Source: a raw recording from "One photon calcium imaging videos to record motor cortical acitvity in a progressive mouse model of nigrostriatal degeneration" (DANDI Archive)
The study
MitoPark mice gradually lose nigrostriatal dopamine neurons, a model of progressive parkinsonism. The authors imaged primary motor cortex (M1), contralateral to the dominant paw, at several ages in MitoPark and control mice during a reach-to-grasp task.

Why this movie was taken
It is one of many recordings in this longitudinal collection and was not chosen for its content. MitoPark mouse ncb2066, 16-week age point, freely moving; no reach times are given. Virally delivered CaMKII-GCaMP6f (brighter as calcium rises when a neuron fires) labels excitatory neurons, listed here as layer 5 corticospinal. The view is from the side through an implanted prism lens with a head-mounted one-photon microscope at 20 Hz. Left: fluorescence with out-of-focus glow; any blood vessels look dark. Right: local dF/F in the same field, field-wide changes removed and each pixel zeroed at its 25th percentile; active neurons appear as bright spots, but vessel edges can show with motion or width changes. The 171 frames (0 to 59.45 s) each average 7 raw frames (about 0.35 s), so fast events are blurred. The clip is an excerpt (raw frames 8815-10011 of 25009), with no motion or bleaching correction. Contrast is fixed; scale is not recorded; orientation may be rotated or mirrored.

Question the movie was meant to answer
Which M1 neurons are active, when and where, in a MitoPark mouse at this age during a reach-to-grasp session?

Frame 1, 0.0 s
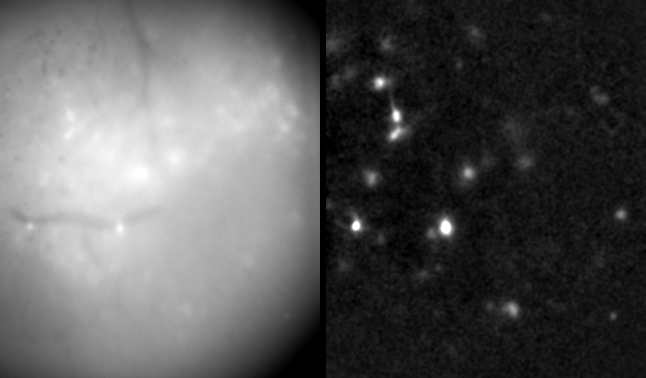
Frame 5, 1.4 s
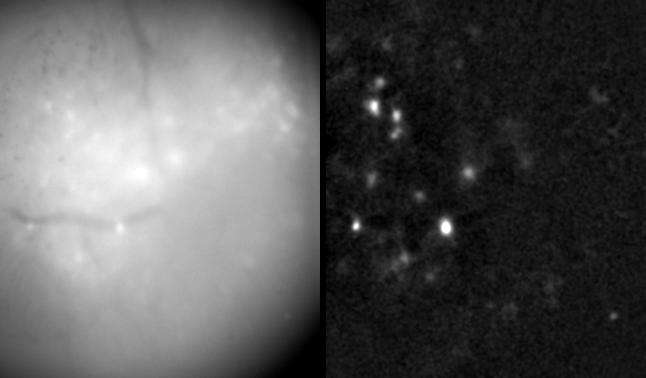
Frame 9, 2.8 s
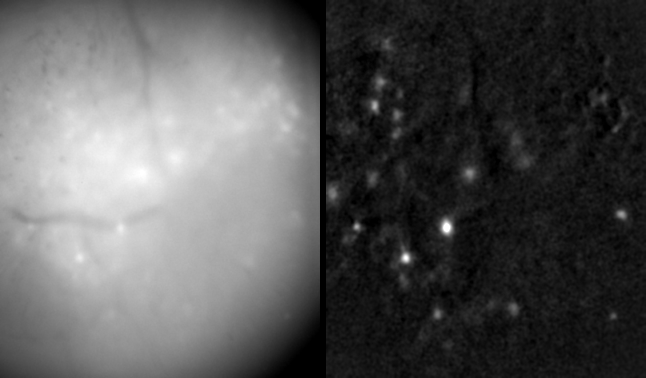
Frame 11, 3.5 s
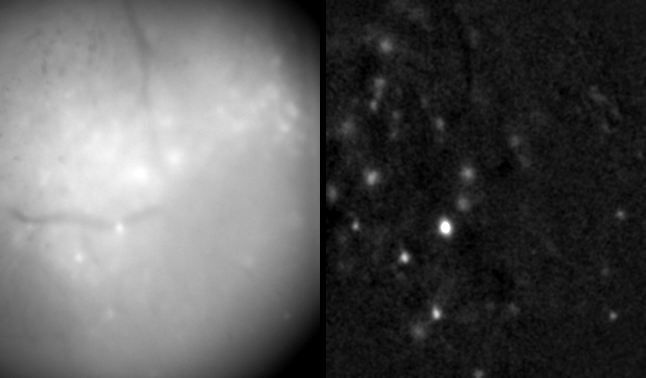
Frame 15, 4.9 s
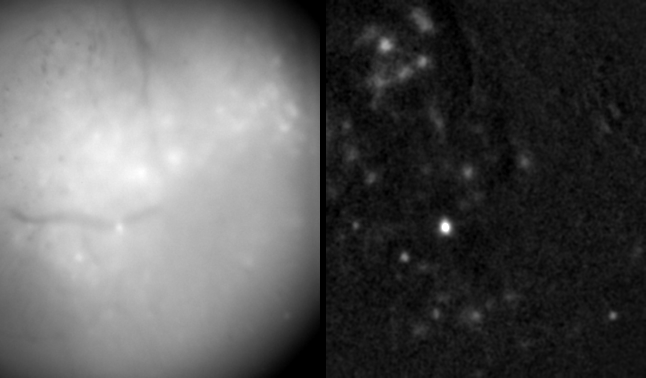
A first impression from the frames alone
Two distant neurons repeatedly fire together, then both fall silent. Seen: the two cells fade together from the start, brighten jointly near 2.4, 6, 8.4 and 11.2 s, and then neither is conspicuous for the rest of the excerpt. Cells lying between them do not follow. The summary records that their match far exceeds time-shifted data and does not follow tissue movement. Inference: they share a long-range input or belong to one functional assembly, and the joint silence suggests a common drive was withdrawn. Local spread is unlikely because the tissue between them stays quiet.

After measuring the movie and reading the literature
Two distant motor-cortex cells repeatedly brighten together
In one minute of recording from a parkinsonian mouse, two motor-cortex cells far apart in the picture brightened together four times in the first 12 seconds and then stayed dim; the match is better than chance, but what caused it, and whether it ever recurs, could not be tested.

First, what could not be tested: no reach times, no 20 Hz data and no full session were available, so the cause of this co-activity and its recurrence are unknown.

What is seen is one pair of cells in one clip. One lies at the far edge of the field, the other below the horizontal vessel, 143 display pixels apart. All four onsets of the first cell are matched within 0.35 s by the second, and four of the second's five are matched by the first. Both then stay within about two noise standard deviations. The match does not rest on any single event, and motion, field brightness, background subtraction and a fixed optical ghost do not explain it.

How surprising is it? Among 1624 distant pairs in the active period it ranks first. Under random shifts, nothing reached it except draws that happened to re-align the pair itself; counted naively, those raise p to 0.027-0.084. Preserving the population's own event timing, the corrected p is 0.046 over only seven active sources. That is real but modest evidence.

The match is not exact. Relative rise size varies from 0.58 to 1.03, and one rise belongs to the lower cell alone, which favours two cells over two parts of one. A third source shares three events with each, and the later silence is shared by 7 of 36 early-active sources.

Shared tuning to a bout of behaviour remains the likeliest account, at about even odds. Image jitter is higher early than late and three of four joint onsets fall near high jitter. But jitter drops about 4.5 s after the last joint onset, does not predict individual transients, and later jitter peaks bring no response. The population's mean changes run opposite to the pair. A dedicated assembly or a withdrawn input is equally untested.

In five other movies no pair met the full criteria. This absence is weak: the test recovered only 33-54% of injected pairs in four of them and under 7% in the same mouse at 14 weeks. Two other MitoPark movies hold significant far pairs on a looser test, from one joint event or from edge signals. No link to dopamine loss follows.

The source preprint measures pairwise correlations and finds no group difference. The nearest opened paper shows that layer 5B movement-related cells are intermingled, with correlation independent of distance. Distant co-activity is thus ordinary; only this particular pair is new. Averaging blurs timing to 0.35 s, and the excerpt covers about 5% of the session, so the silence may be specific to this minute.

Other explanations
1. Dedicated assembly or private shared input, about 17%. For: partial difference r 0.81 after removing population mean, motion and brightness. Against: 4 matched onsets in one bout, no recurrence afterwards, a partly matching third source. The needed full-session and 20 Hz tests were not possible.

2. Chance coincidence found post hoc, about 15%. For: with population timing preserved, corrected p is only 0.046; one clip; the first reader picked the pair. Against: no null draw reached it unless it re-aligned the pair itself; no single event carries it.

3. Two compartments of one layer 5 neuron, about 10%. For: tight soma-tuft coupling (PMC6974354), side view. Against: rise ratio 0.58 vs 1.03 beyond noise, B alone at f23, round spots, no visible process. Scale unknown. PMC6974354 also reports somatic events that fail to reach the tuft, so one-sided events alone do not exclude this.

4. Ghost, scatter, motion, subtraction or display artefact, about 4%. Against: present in the left panel without subtraction, variable ratio, regressors leave r 0.88-0.90, nine ghost-displacement tests |r| at most 0.15.

5. Pathological parkinsonian synchrony, under 4%. For: significant far pairs were found in 3 of 4 MitoPark movies and 0 of 2 controls, but in the two other MitoPark movies these are a single joint event or edge/motion signals, and too few movies exist to compare groups. Against: the paper reports no group difference in pairwise correlations.

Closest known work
Nearest opened paper: PMC9620742 (passages), mouse motor cortex layer 5B. Same: movement-related neurons are intermingled across the field and pair correlation does not depend on distance. Differs: head-fixed lever task, healthy mice, mostly weak correlations. What is left as new: only one tightly matched distant pair in one freely moving MitoPark clip.

PMC13252005 (source; passages opened). Same: pairwise synchrony and reach-modulated groups in this preparation. Differs: distributions, not a specific distant pair.

PMC10175564 (passages opened), corticospinal neurons. Same: co-activation of pairs during movement. Differs: isometric pull learning, no distant-pair case.

PMC4451462 (passages opened), layer 5B. Same: firing enhanced or suppressed between quiet and movement. Differs: patch clamp, single cells.

PMC6974354 (passages opened). Bears on the same-neuron rival: soma-tuft coupling in V1 layer 5.

PMC13331482 (abstract only). Intermingled response profiles in a mouse reach-to-grasp task; layer 2/3, head-fixed.

PMC6757377 (abstract only). Corticospinal ensembles defined by their projections.

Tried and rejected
- Motion or field brightness drives both: partial r 0.88-0.90.
- Only the shared on/off envelope: the match survives nulls confined to f1-36, but with population timing preserved it is marginal after correction (p 0.046).
- One event carries the correlation: dropping each leaves 0.79-0.86.
- Local spread along the line: 0 of 3 points follow.
- Ghost at fixed displacement and background subtraction: no support.
- The blob beside B (about 185,299): bright mainly at f15-18, not at the joint peaks f8, f25, f33.
- Consistent lead of E over B: E rises earlier in three rises, but 0.35 s frames and few events; not claimed.
- Silence timed to the end of movement: not supported, jitter changes at frame 46.
- Recurrence at 14 weeks: the test recovers 13/200 injected pairs there, so unusable.
- Other top main-movie pairs: (290,128)-(281,61) is in a region treated as motion-edge texture; (42,170)-(88,79) rests mainly on one event, though it also exceeds the 95% null.

Processing. The 7-frame average could make events up to 0.35 s apart look simultaneous, but could not create four matched onsets over 9 s. The excerpt is 1,197 of 25,009 raw frames, so "then silent" may hold only for this minute.

